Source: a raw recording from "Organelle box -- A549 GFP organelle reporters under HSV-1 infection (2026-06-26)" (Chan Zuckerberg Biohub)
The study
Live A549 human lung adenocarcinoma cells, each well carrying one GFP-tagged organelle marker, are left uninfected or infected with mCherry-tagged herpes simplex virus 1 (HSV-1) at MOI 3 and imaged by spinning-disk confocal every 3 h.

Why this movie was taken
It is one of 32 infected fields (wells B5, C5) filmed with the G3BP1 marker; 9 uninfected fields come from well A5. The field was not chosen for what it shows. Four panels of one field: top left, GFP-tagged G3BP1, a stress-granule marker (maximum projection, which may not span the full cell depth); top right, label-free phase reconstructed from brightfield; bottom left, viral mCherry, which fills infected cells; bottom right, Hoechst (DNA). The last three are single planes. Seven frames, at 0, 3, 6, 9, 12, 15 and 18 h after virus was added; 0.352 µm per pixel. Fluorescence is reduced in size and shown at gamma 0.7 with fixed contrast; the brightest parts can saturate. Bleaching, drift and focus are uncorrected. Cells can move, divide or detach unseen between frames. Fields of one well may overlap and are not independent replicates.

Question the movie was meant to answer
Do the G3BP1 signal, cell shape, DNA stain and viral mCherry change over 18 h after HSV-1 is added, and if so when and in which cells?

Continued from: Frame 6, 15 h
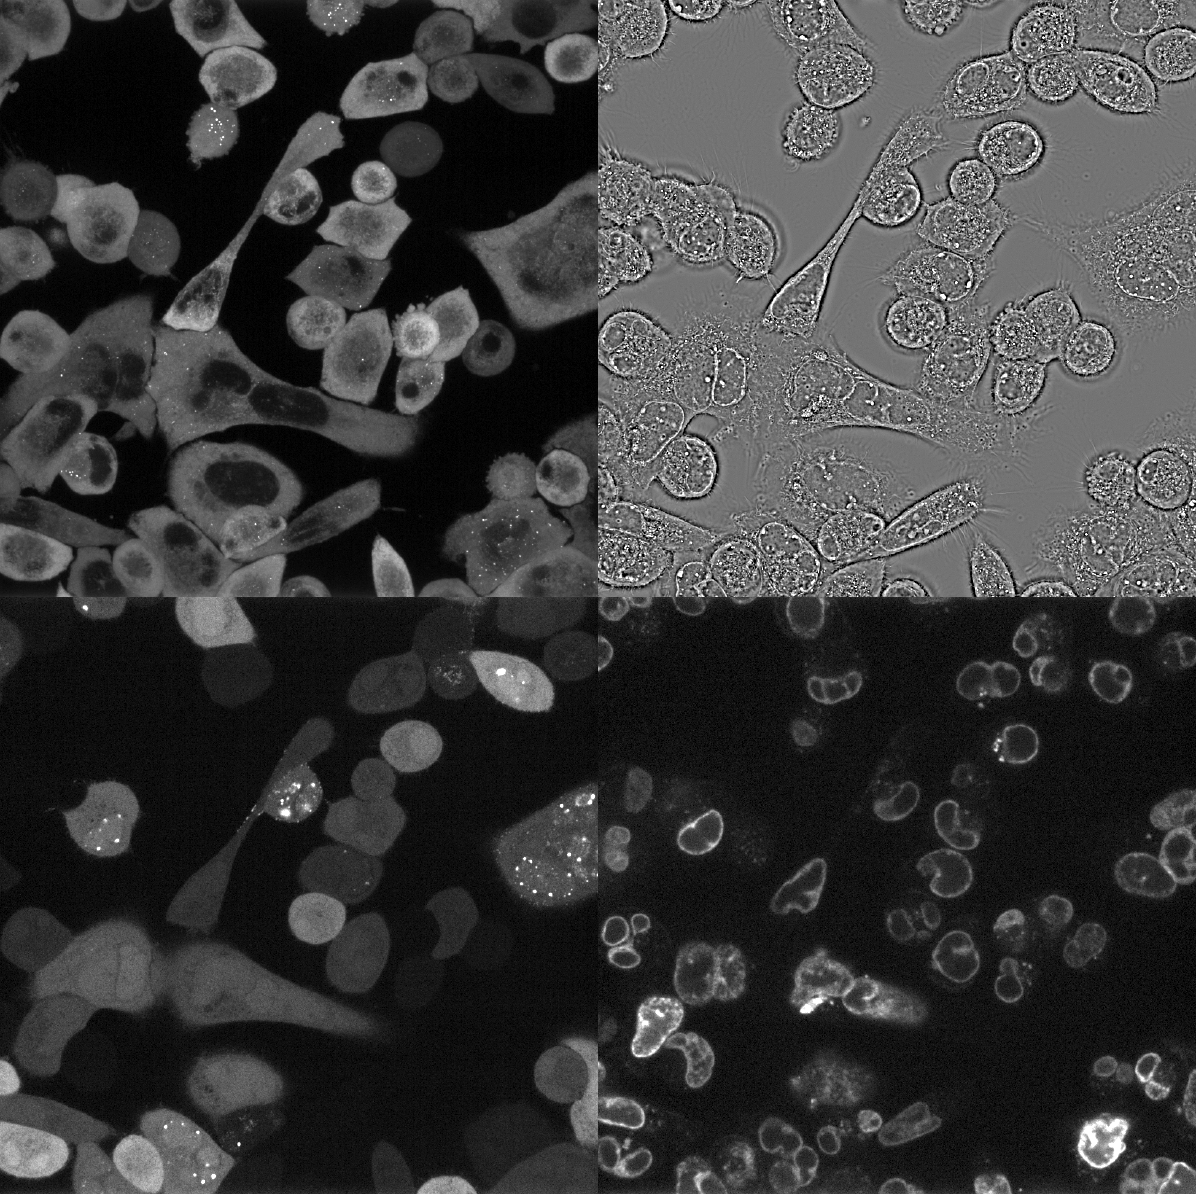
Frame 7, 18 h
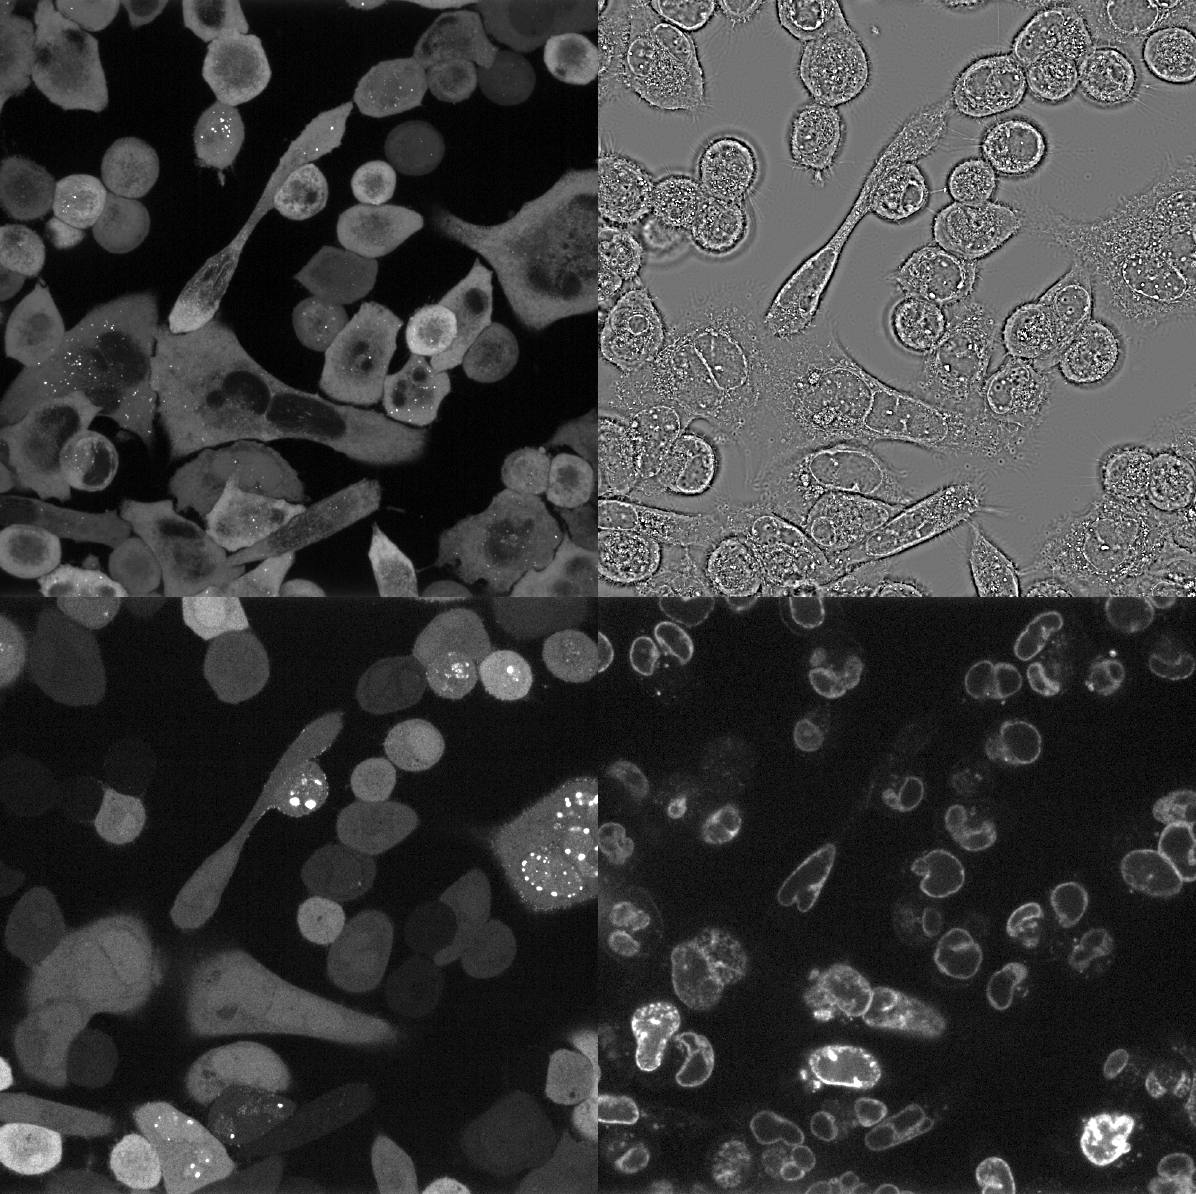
Late infection no longer reliably keeps G3BP1 dispersed. The left flat cell, mCherry-positive since 9 h, has gone from a few foci to dozens, while its similarly positive neighbour stays mostly diffuse, so reporter level alone does not set the response; viral antagonism may be waning, or RNase L active. Condensation also declines elsewhere: the broad lower-right cell has fewer and dimmer foci as its weak mCherry keeps rising. The small granule-bearing cell near the top remains mCherry-negative.

Another positive broad cell, just below the flat pair, has lost nuclear exclusion of G3BP1: nuclear signal has risen about fivefold to match a cytoplasm that has itself dimmed, while its DNA has become a bright, clumped rim. Its nuclear barrier may be failing, though focus contributes to the DNA change.

In the right-edge cell, mCherry spots are larger and brighter, suggesting growth or fusion of aggregates or lysosomes. Weak expression has reached late cells, including the lower spindle and the central cell that was granule-rich at 6 and 9 h. That cell has lost its foci, has turned from blebbed to smooth and round, and now has faint mCherry and rim-stained DNA, so its blebbing did not mark imminent death and its earlier condensation probably reflected a delayed infection.

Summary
These A549 cells show HSV-1 expression and a G3BP1 response advancing unevenly. G3BP1 is normally dispersed; when translation stalls or mRNA decays it can condense with RNA, and viral proteins can oppose this. At 0 h the layer is nearly confluent, with dispersed G3BP1 and no viral mCherry. By 3 h some cells are pulling in their edges; retraction and rounding continue to about 9 h, when cover has dropped from almost nine tenths of the field to under three fifths, though some cells later become angular again. At 6 h about half a dozen mCherry-negative cells carry G3BP1 foci, and at least three others become faintly mCherry-positive. Expression reaches well over a dozen cells by 9 h and most by 12 to 15 h. DNA increasingly forms rims around dim interiors, consistent with replication compartments displacing chromatin. Strong mCherry and foci are largely separate until 12 h; by 15 to 18 h foci appear in some positive cells and decline in others, and some granule-bearing cells become positive. Uninfected fields keep spreading and dividing without these changes, so infection very probably drives them, though not in synchrony.

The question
The movie answers most of this when set beside uninfected fields. All four readouts change. Cell shape changes first (3 h), in cells that often lack mCherry. G3BP1 foci appear in a minority at 6 h, mostly mCherry-negative at first, then in some positive cells at 15 and 18 h. Viral mCherry is faint in about three cells at 6 h, in about a quarter of the cell area at 9 h and over three quarters by 15 h. DNA rims appear from 6 h and mark about half of nuclei by 15 h, in positive and some negative cells. G3BP1 signal within cells also falls by about 40%, as in a field of the other infected well, against about 9% in two uninfected fields, so bleaching alone does not explain it; host shutoff could. In those uninfected fields, cell cover rises, mitoses continue, nuclei almost never look hollow, G3BP1 shows only sparse dots, and mCherry stays at background. Limits remain: they come from one sparser well, mCherry reports infection late, and 3 h gaps, focus changes and cell movement limit tracking.

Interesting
1. Two adjoining flat cells with similar mCherry differ at 18 h: one gains dozens of G3BP1 foci, the other stays mostly diffuse. Their antiviral responses may differ despite similar reporter. The difference is clear; the cause is unknown. In other work, double-stranded RNA makes wild-type A549 cells form small RNase L-dependent G3BP1 bodies rather than canonical stress granules (PMC7008361). Test with PKR and RNase L knockouts, eIF3 and poly(A) staining, and phospho-eIF2α.

2. At the right edge, two separate cells at 9 h seem to give one broad, multinucleate body by 12 h, whose even mCherry becomes many spots at 15 h, larger and brighter by 18 h. mCherry resists acid quenching (PMC3931630), so lysosomal accumulation is possible, as is aggregation. The spotting is clear, though focus may affect spot size; fusion and spot identity are guesses. Test with LAMP1 staining, bafilomycin and a membrane dye to check for fusion.

3. The broad cell below the flat pair loses nuclear exclusion of G3BP1 by 18 h, nuclear signal rising about fivefold to the level of a dimmer cytoplasm, with bright, clumped DNA but mCherry retained. Its nuclear barrier may have failed without full lysis. Confidence in the cause is low: one cell, and an overlapping neighbour. Test with an NLS reporter, lamin imaging and a viability dye at shorter intervals.

